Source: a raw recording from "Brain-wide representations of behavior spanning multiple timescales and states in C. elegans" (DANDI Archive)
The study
The authors image calcium in neurons across the head of freely crawling adult C. elegans while measuring locomotion and feeding, to ask how neurons represent behaviour, over which timescales, and how this depends on the animal's state.

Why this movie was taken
It is one of 38 worms, a baseline recording without stimulus; the excerpt was not chosen for its content. Young adult, NeuroPAL strain SWF702. Spots are neuronal nuclei, not identified here. Left: GCaMP (brighter when calcium rises) as recorded, turning with the head. Top right: GCaMP, centred and rotated to hold the head roughly still. Bottom right: calcium-insensitive red nuclear markers, aligned alike; changes shared with this panel are motion or focus. Maximum depth projection, lightly smoothed, so nuclei at different depths overlap; fast movement smears them. Contrast is fixed; bleaching is uncorrected. 100 frames, about 0.6 s apart, 0 to 59.55 s (volumes 447-546 of 1600); 0.36 µm per pixel. Separately scored reversals (backward crawling): 0.0-1.8, 14.4-22.3 and 53.6-59.6 s; otherwise mostly forward. Feeding varied from 0.1 to 1.3 pumps/s (6 s means).

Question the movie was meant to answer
Does GCaMP brightness change in any head nuclei independently of the red channel, and if so, where, when, and with any relation to crawling direction or feeding?

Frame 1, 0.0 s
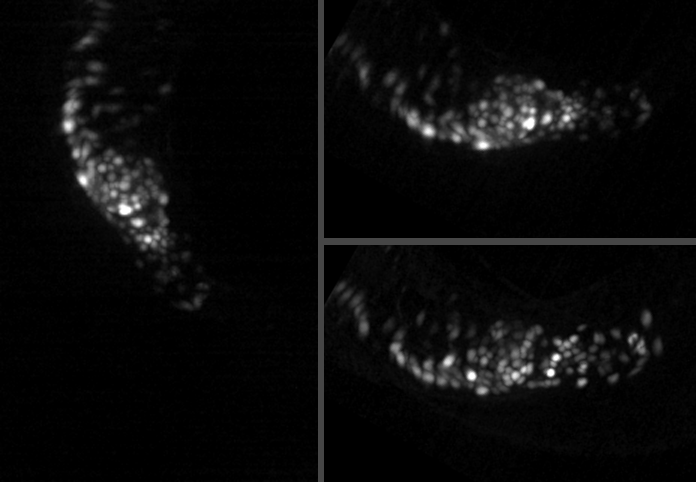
The head nervous system of a crawling worm is filmed here as it works. Each spot is a neuronal nucleus. Most pack into the ganglia around the nerve ring, where the neurons exchange synapses, while sparser nuclei reach toward the nose. The chain trailing backward along one edge is probably the retrovesicular ganglion and ventral cord, whose motor neurons drive the body wall.

Calcium enters depolarised neurons and raises GCaMP fluorescence, with nuclear signals probably following somewhat slowly. From other work, interneurons such as AVA, AVE and RIM are active during reversals, AVB and RIB during forward runs, and pharyngeal neurons control pumping. The recording asks which nuclei change with such behaviours, using the red markers to rule out motion and focus.

The worm is scored as finishing a reversal, so some bright nuclei may belong to the backward circuit. GCaMP is strongest in a few nuclei in the anterior half of the dense cluster and along the presumed ventral edge, whereas the red markers peak in other cells. Nuclei near the nose are dim in GCaMP but clear in red, so neurons are present there. Low calcium or weak GCaMP expression could explain this; one frame cannot separate activity from expression, and only changes over time will.

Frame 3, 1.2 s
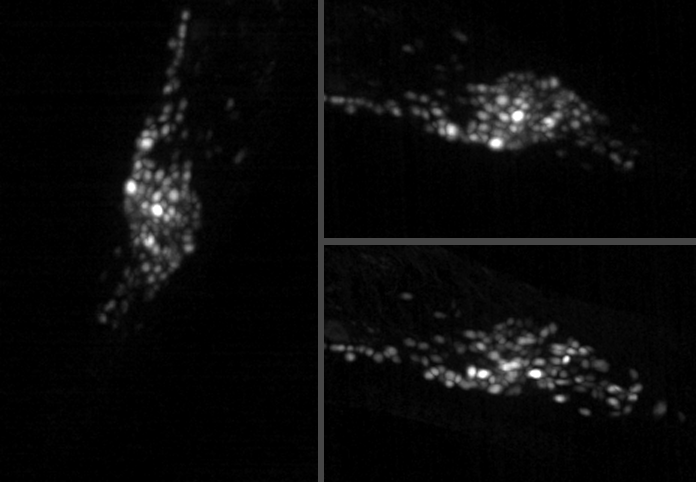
The head swings from a dorsal bend to a ventral one while the worm is still scored as reversing. The body was curved away from the presumed ventral side; by 0.6 s the neck has largely straightened, and by 1.2 s the nose tips toward the ventral side. Ventral neck muscles are probably contracting as dorsal ones relax. In other work, SMD and RMD motor neurons drive such head bends, but none can be identified here.

GCaMP gives no clear sign of a matching calcium switch. The brightest nucleus in the central cluster, one on the ventral edge and one farther back in the chain all stay bright, so these cells have either sustained calcium or strong expression. The bright nuclei just in front of the central one look less prominent at 1.2 s, but the red-marked nuclei rearrange too as the tissue bends, so changed overlap or focus could explain this.

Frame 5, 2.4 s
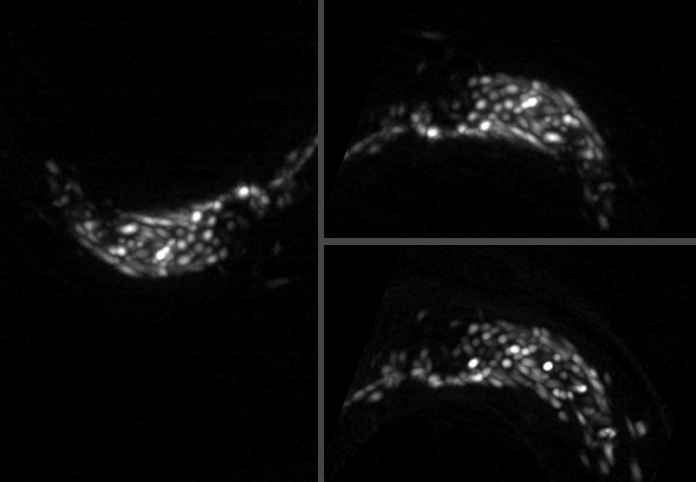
The worm ends its reversal and throws its head into a deep bend toward the presumed ventral side, reorienting for the next forward run. At 1.8 s the bend is sharpest in front of the main cluster; by 2.4 s the ganglia themselves lie along the arc and the head points in a new direction. Ventral neck muscles are probably contracting strongly. In other work, SMDV and RIV are active in turns and more so in ventral ones (PMC13246447), though neither can be identified here.

The bright central nucleus and two along the ventral edge stay bright past the scored end of backward crawling. Slow calcium clearance could explain this, as could activity unrelated to reversal or strong expression. A nucleus in the rear of the cluster, dim in GCaMP until now, has brightened by about a third since 1.2 s while the red signal at its place stays low, a first hint of calcium rising as the reversal ends. A nucleus near the inner side of the bend also stands out at 2.4 s without an equally bright red counterpart, but nuclei ahead of the ring were already about as bright at 0.6-1.8 s, so it cannot be called a rise. The streaked nuclei along the arc appear in red too, so they reflect motion or bending.

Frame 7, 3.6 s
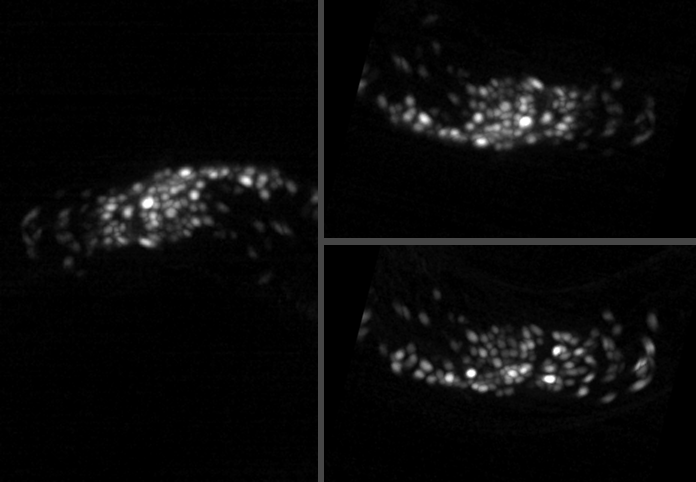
The worm unwinds its deep ventral bend within about 0.6 s and then curves mildly the other way. The head is nearly straight at 3.0 s, and by 3.6 s the ganglia and ventral chain form an arc that is concave dorsally. Probably the ventral neck muscles have relaxed while dorsal ones contract, as forward undulation resumes after the turn. In other work, dorsal and ventral head motor neurons alternate in this way.

The central nucleus and the two bright ventral-edge nuclei persist through the reversal of the bend, so they do not visibly follow head curvature at this pace. The central one keeps its place relative to the red-marked nuclei around it, so it is probably the same cell throughout.

Two other nuclei are brightening as forward crawling begins. The rear-cluster nucleus now has about 1.7 times its GCaMP signal of 1.2-1.8 s, and a dorsal-edge nucleus has gained roughly half. Their red signal has not risen with them and the gain spans both a ventral and a dorsal bend, so calcium has probably risen in both, although changing overlap is harder to exclude at the dorsal edge.

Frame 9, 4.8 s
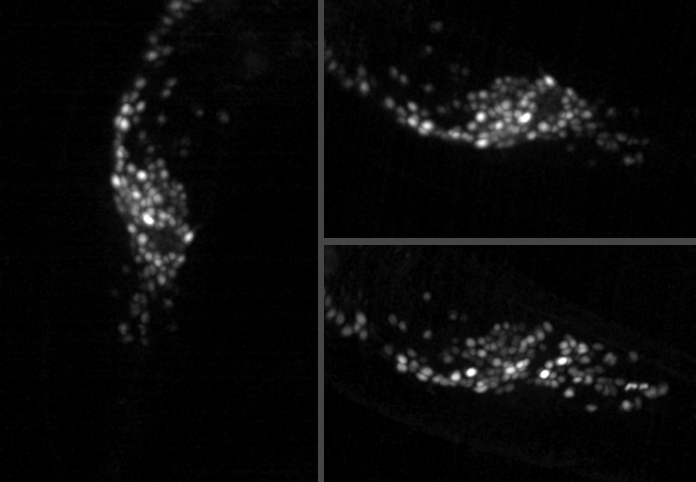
The worm now crawls forward with a travelling body wave: the dorsal bend that spanned the ganglia at 3.6 s moves back into the neck by 4.8 s, while the nose starts the next ventral bend. The presumed ventral chain still curves dorsally behind the main cluster as the head tapers ventrally, giving a shallow S. Dorsal muscle contraction is probably spreading backward as ventral muscles take over nearer the nose. In other work, head motor neurons and stretch feedback help produce this sequence.

Beneath these head swings, calcium keeps climbing in two nuclei. The rear-cluster nucleus has nearly doubled its GCaMP signal since the end of the reversal, and the dorsal-edge nucleus has gained by more than half, each rising steadily from volume to volume while its red signal stays flat. The dorsal-edge cell borders a nucleus-poor gap, probably the nerve ring neuropil, and the bright central nucleus sits just behind that gap. The central nucleus is still as bright as during the reversal, and the ventral-edge one has lost only about a seventh, so the cells that were bright in the reversal overlap for a few seconds with the ones now rising.

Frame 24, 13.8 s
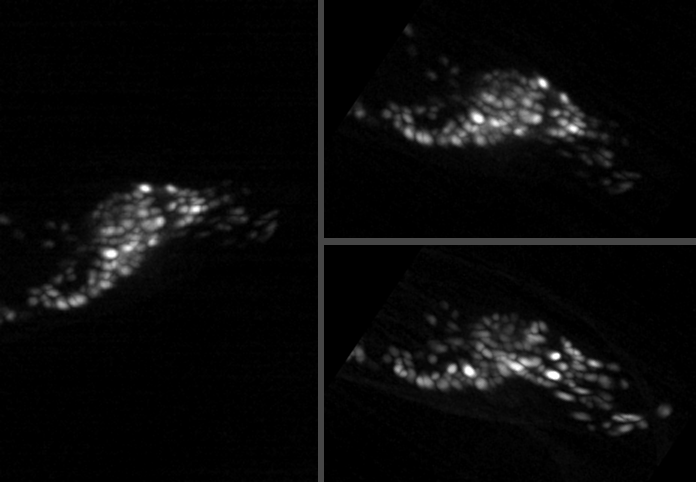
During this forward run, some neurons change calcium on a scale of seconds, slower than the head swings. The worm bends its head ventrally near 9 s, straightens, curves mildly dorsally by 12-13 s, then tips the nose ventrally again by 13.8 s. Through these swings the bright ventral-edge nucleus below the main cluster loses nearly half its GCaMP signal between 4.8 and 13.8 s, fading into its neighbours by about 9 s, and the chain nucleus fades by about a third, while red markers at the same places fall much less. Their calcium has probably fallen since the reversal, so strong expression alone no longer explains their earlier brightness. The central nucleus loses its lead but declines less, by about a fifth.

The rear-cluster nucleus reaches roughly twice its reversal level by 5.4 s and stays there through both bends. The dorsal-edge nucleus climbs further and holds. A third, smaller nucleus between the rear-cluster and central ones has also about doubled since the reversal. These three probably carry a sustained forward-run signal. Brighter nuclei ahead of the nerve ring at 13.8 s are less convincing, because both channels smear there.

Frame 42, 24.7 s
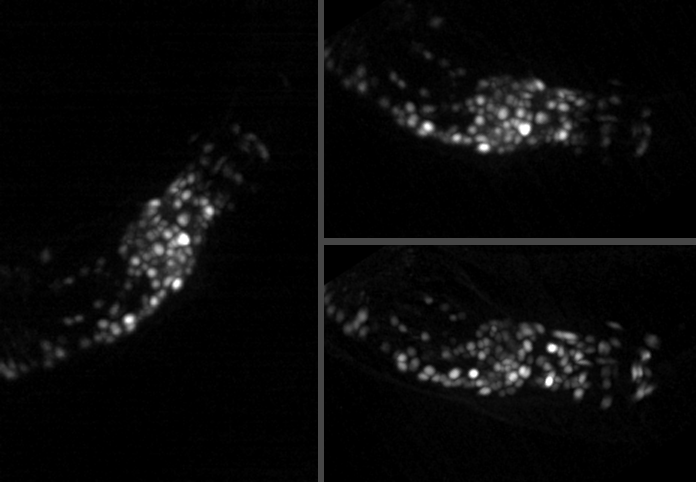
The neurons return to the pattern seen around the first reversal, so it probably reflects backward-crawling activity. The worm was scored as reversing from 14.4 to 22.3 s. The dorsal-edge nucleus falls to about half within roughly a second of the start, and the smaller forward nucleus and the rear-cluster one follow within 2-4 s. The reversal set builds more slowly: the ventral-edge nucleus doubles between about 15 and 19 s, and by 19.8 s it, the central nucleus and one farther back in the chain stand out. Red signal at these places changes little and the pattern persists through changing bends, so neither motion nor constant strong expression fits. Calcium has probably risen again, as known for reversal neurons such as AVA, AVE and RIM (PMC8570696), but crowding prevents identification.

After the reversal the worm bends dorsally, then moves fast enough at 24.1 s to smear both channels. The three nuclei remain bright at 24.7 s, consistent with slow calcium decay or continued activity. Feeding differed between the two reversals, about 0.1 pumps/s around the first and 0.7-0.9 around this one, yet the same nuclei led in both, so they do not simply report pumping.

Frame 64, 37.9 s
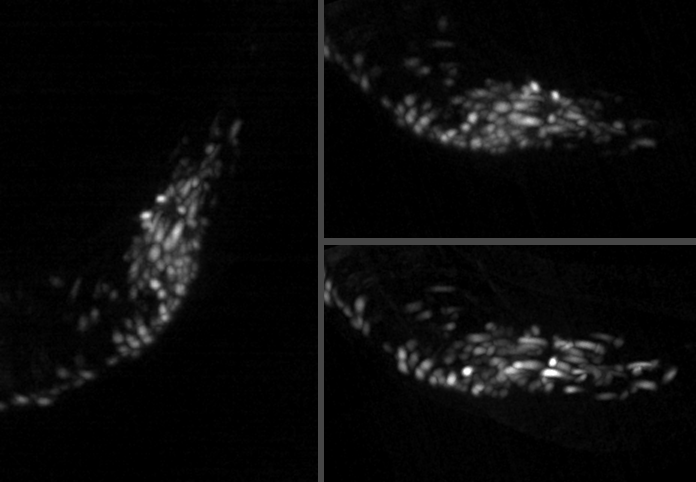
The head neurons have switched back to their forward-crawling pattern, so the alternation between two activity states has now repeated. The switch is lopsided in time. The rear-cluster nucleus and the smaller forward nucleus in front of it are bright again by about 26 s and the dorsal-edge nucleus by about 28 s, whereas the reversal-associated nuclei fade slowly: the ventral-edge and chain nuclei fall halfway by about 30-31 s and the central one only by about 35 s. Both sets are therefore bright together for several seconds. Slow calcium clearance or true co-activity could explain this. Smearing at 37.9 s lowers peaks in both channels, but sharper earlier volumes show the same loss, so calcium has probably fallen.

The forward nuclei keep their prominence as the head swings from a deep ventral bend to a dorsal one. They therefore seem to follow crawling direction more than head curvature, as AVB and RIB do in other work (PMC8570696). A strong red nucleus lies close to the rear one, but it was also bright at 24.7 s, so the GCaMP gain is not simply marker intensity. A second dorsal nucleus, just ahead of the nerve ring, climbs gradually through the run and stands out by about 36 s, a candidate rise.

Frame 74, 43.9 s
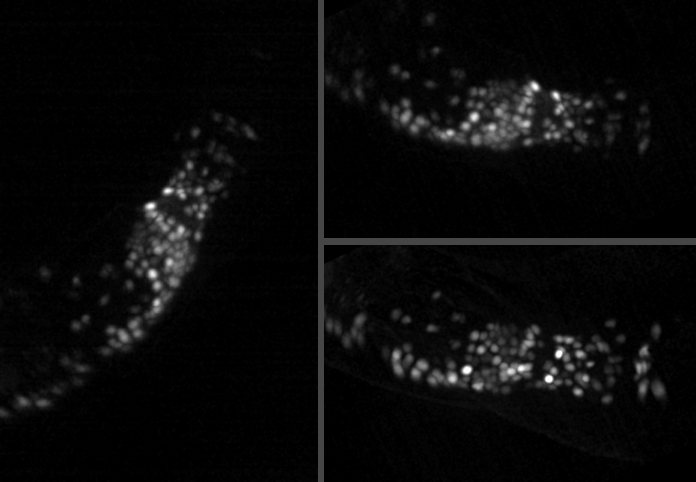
The forward-crawling activity pattern holds through this stretch, so it behaves as a sustained state spanning several head bends rather than a response to each one. The dorsal-edge nucleus and the rear-cluster nucleus stay among the brightest as the nose swings ventrally at 40.9 s and the neck curves mildly dorsally by 43.9 s. Both channels smear at 39.1-39.7 s, but both nuclei are prominent again once the tissue sharpens.

The second dorsal nucleus, just ahead of the nerve ring gap, also persists, with only modest red signal at its position. A sustained calcium rise is therefore more likely than passing overlap. The sharper view also shows that the strong red nucleus beside the rear-cluster cell is a separate neighbour with weaker GCaMP.

The reversal-associated nuclei do not regain their lead, and the central one keeps sinking, more than the mild overall dimming expected from bleaching, consistent with low calcium while the backward circuit is quiet. Feeding has risen to about 0.8-1.3 pumps/s, from 0.1-0.2 early in the first forward run, yet the rear-cluster and dorsal-edge nuclei are no brighter than then. They follow the forward state rather than pumping rate. They may, as AVB and RIB do in other work, help maintain the run, but their identity remains open.

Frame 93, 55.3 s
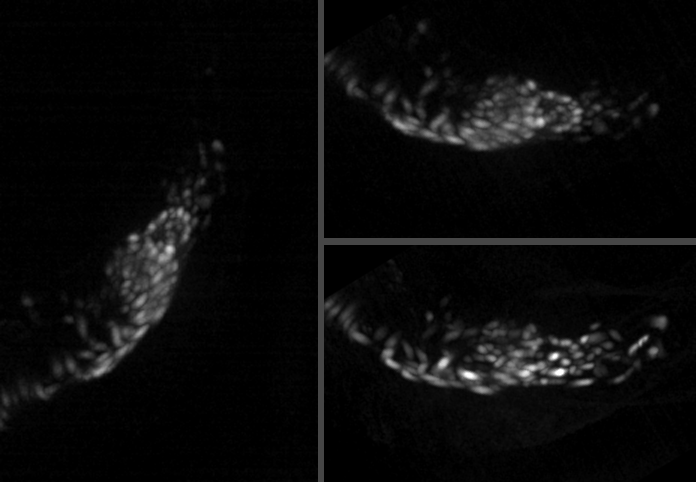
The head neurons are leaving their forward-crawling state as a new reversal starts, scored from 53.6 s. The rear-cluster nucleus still leads through the ventral head bend at 50.5-51.1 s. It begins to dim at about 52 s, when the worm's mean speed has dropped to near zero, and by 55.3 s it has lost half its signal and no longer stands out. The second dorsal nucleus, ahead of the nerve ring, peaks at 52.3 s and halves by 54.7 s, and the dorsal-edge nucleus falls by about a third over the same few seconds. The last volume is smeared, but strong red nuclei stay bright near the rear cell and the GCaMP loss begins in sharper volumes, so calcium has probably fallen. Bleaching would not act this abruptly.

The central nucleus just behind the nerve ring gap gains prominence by 54.7-55.3 s without a matching red change. It holds the same place among the red-marked nuclei as the earlier reversal-associated cell, so that cell is probably recovering; its ventral-edge and chain partners do not yet stand out. The loss at a third direction change strengthens the link to crawling direction. Inhibition between backward and forward circuits, such as RIM tyramine acting on AVB (PMC8570696), could produce it.

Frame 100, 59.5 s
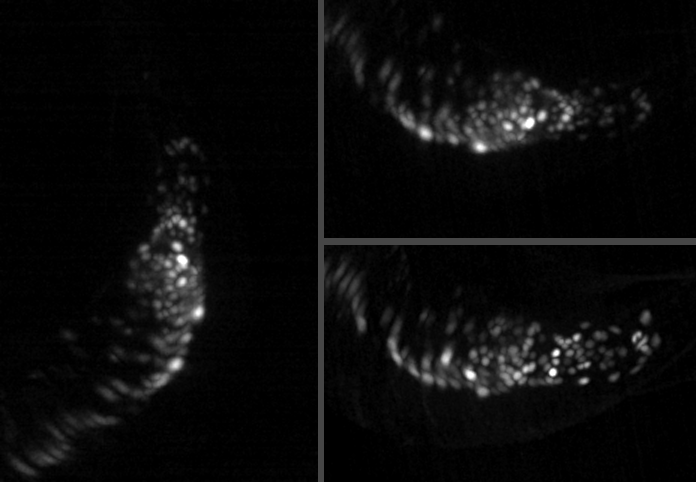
The reversal-associated neurons now come up together as the worm keeps crawling backward, completing a third appearance of this pattern. The central nucleus just behind the nerve ring gap leads from 55.9 s and about doubles by 57.7-58.3 s, reaching its level in the earlier reversals. Its ventral-edge partner separates from its neighbours by about 57.7-58.9 s, at more than twice its signal of 55.3 s, and the chain nucleus is clearest at 58.9-59.5 s. Two smaller nuclei flanking the central one, one behind it and one toward the ring gap, also gain. Red signal at the central and ventral-edge places hardly changes, and the brightening persists as the head bends ventrally and then dorsally, so calcium has probably risen. The last step at the ventral edge is less certain, because the tissue bends and smears there.

The gradual build-up over seconds fits sustained depolarisation read out by slow nuclear GCaMP, and it trails the fall of the forward nuclei by 2-3 s. The rear-cluster and dorsal-edge nuclei are now at less than half of their forward-run level, consistent with opposing forward and backward states. Pumping is about 1.1 per second here but was about 0.1 around the first reversal, so the pattern follows direction, not feeding rate. Cell identities remain unresolved.

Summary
The worm's head neurons alternated between two activity patterns that followed crawling direction. Around the reversals scored at 0-1.8, 14.4-22.3 and 53.6-59.6 s, GCaMP was strongest in a central nucleus behind the nerve ring gap, one on the presumed ventral edge and one in the chain behind. During forward runs these faded, and a dorsal-edge nucleus, a rear-cluster nucleus and a smaller nucleus between the rear-cluster and central ones about doubled. The switches were uneven in time. At the second and third reversals the dorsal-edge nucleus fell by half within about a second of the scored start, and the reversal set reached its halfway point 2-4 s after it. After reversals the forward set was back within about 2-6 s, while the reversal set took about 5-13 s to fall halfway. Each pattern outlasted several head bends, so it probably reflects a sustained motor state. In other work, AVA, AVE and RIM support backward crawling and AVB and RIB forward crawling, and RIM tyramine inhibits AVB (PMC8570696); this movie shows neither identities nor mechanism.

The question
Largely answered for direction, partly for feeding. Some nuclei change GCaMP without a matching red change. Between forward and backward crawling the ventral-edge nucleus changes about twofold (about 860 against 345-485 units), the rear-cluster nucleus about twofold the other way (about 400 against 770-860) and the dorsal-edge one likewise (about 370 against 650-810), while red at the same places changes far less. The central nucleus reaches the display ceiling in reversals, so its change is underestimated. Overall GCaMP dimmed by about a fifth over the minute, too slowly to explain the switches, and the pattern returned. Feeding does not explain them: the reversal set led at about 0.1, 0.7-0.9 and 1.1 pumps/s, and the forward set led both at 0.2 and at 1.3 pumps/s. No nucleus stood out as following pumping, but ten 6 s averages are too few to exclude one. Crowding in the projection, smearing and only three reversals, two of them cut off by the excerpt, limit confidence; the chain nucleus could not be traced reliably in the second half.

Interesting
1. The switch is asymmetric. Forward nuclei fall quickly at a reversal, but both sets are bright together for several seconds after one (3.6-6 s and about 26-30 s). This could be slow nuclear GCaMP decay or true co-activity around the turn. Fairly sure of the overlap, unsure of its cause. Test: compare cytoplasmic and nuclear GCaMP, or record voltage, aligned to many reversal ends.

2. The chain nucleus joins the reversal pattern (0.0, 19.8-24.7, 59.5 s). It may be a retrovesicular ganglion cell, perhaps an A-type motor neuron, a class that AVA innervates for backward crawling (PMC5780044). Fairly sure of the timing, unsure of identity. Test: identify it by NeuroPAL colours, then silence AVA and see whether its rise is lost.

3. A second dorsal nucleus, just ahead of the nerve ring gap, climbs slowly through the long forward run (about 29-37 s), stays bright to 52.3 s and halves by 54.7 s as the third reversal starts. It is therefore unlike the dorsal-edge nucleus, which is bright early in each run. In other work forward-active neurons differ in this way: RID switches on at run start and stays high, whereas RME ramps through the run (PMC13246447); whether these are those cells is a guess. Moderate confidence in the ramp. Test: identify both by NeuroPAL colours and align their red-normalised traces to run starts across all 1600 volumes.

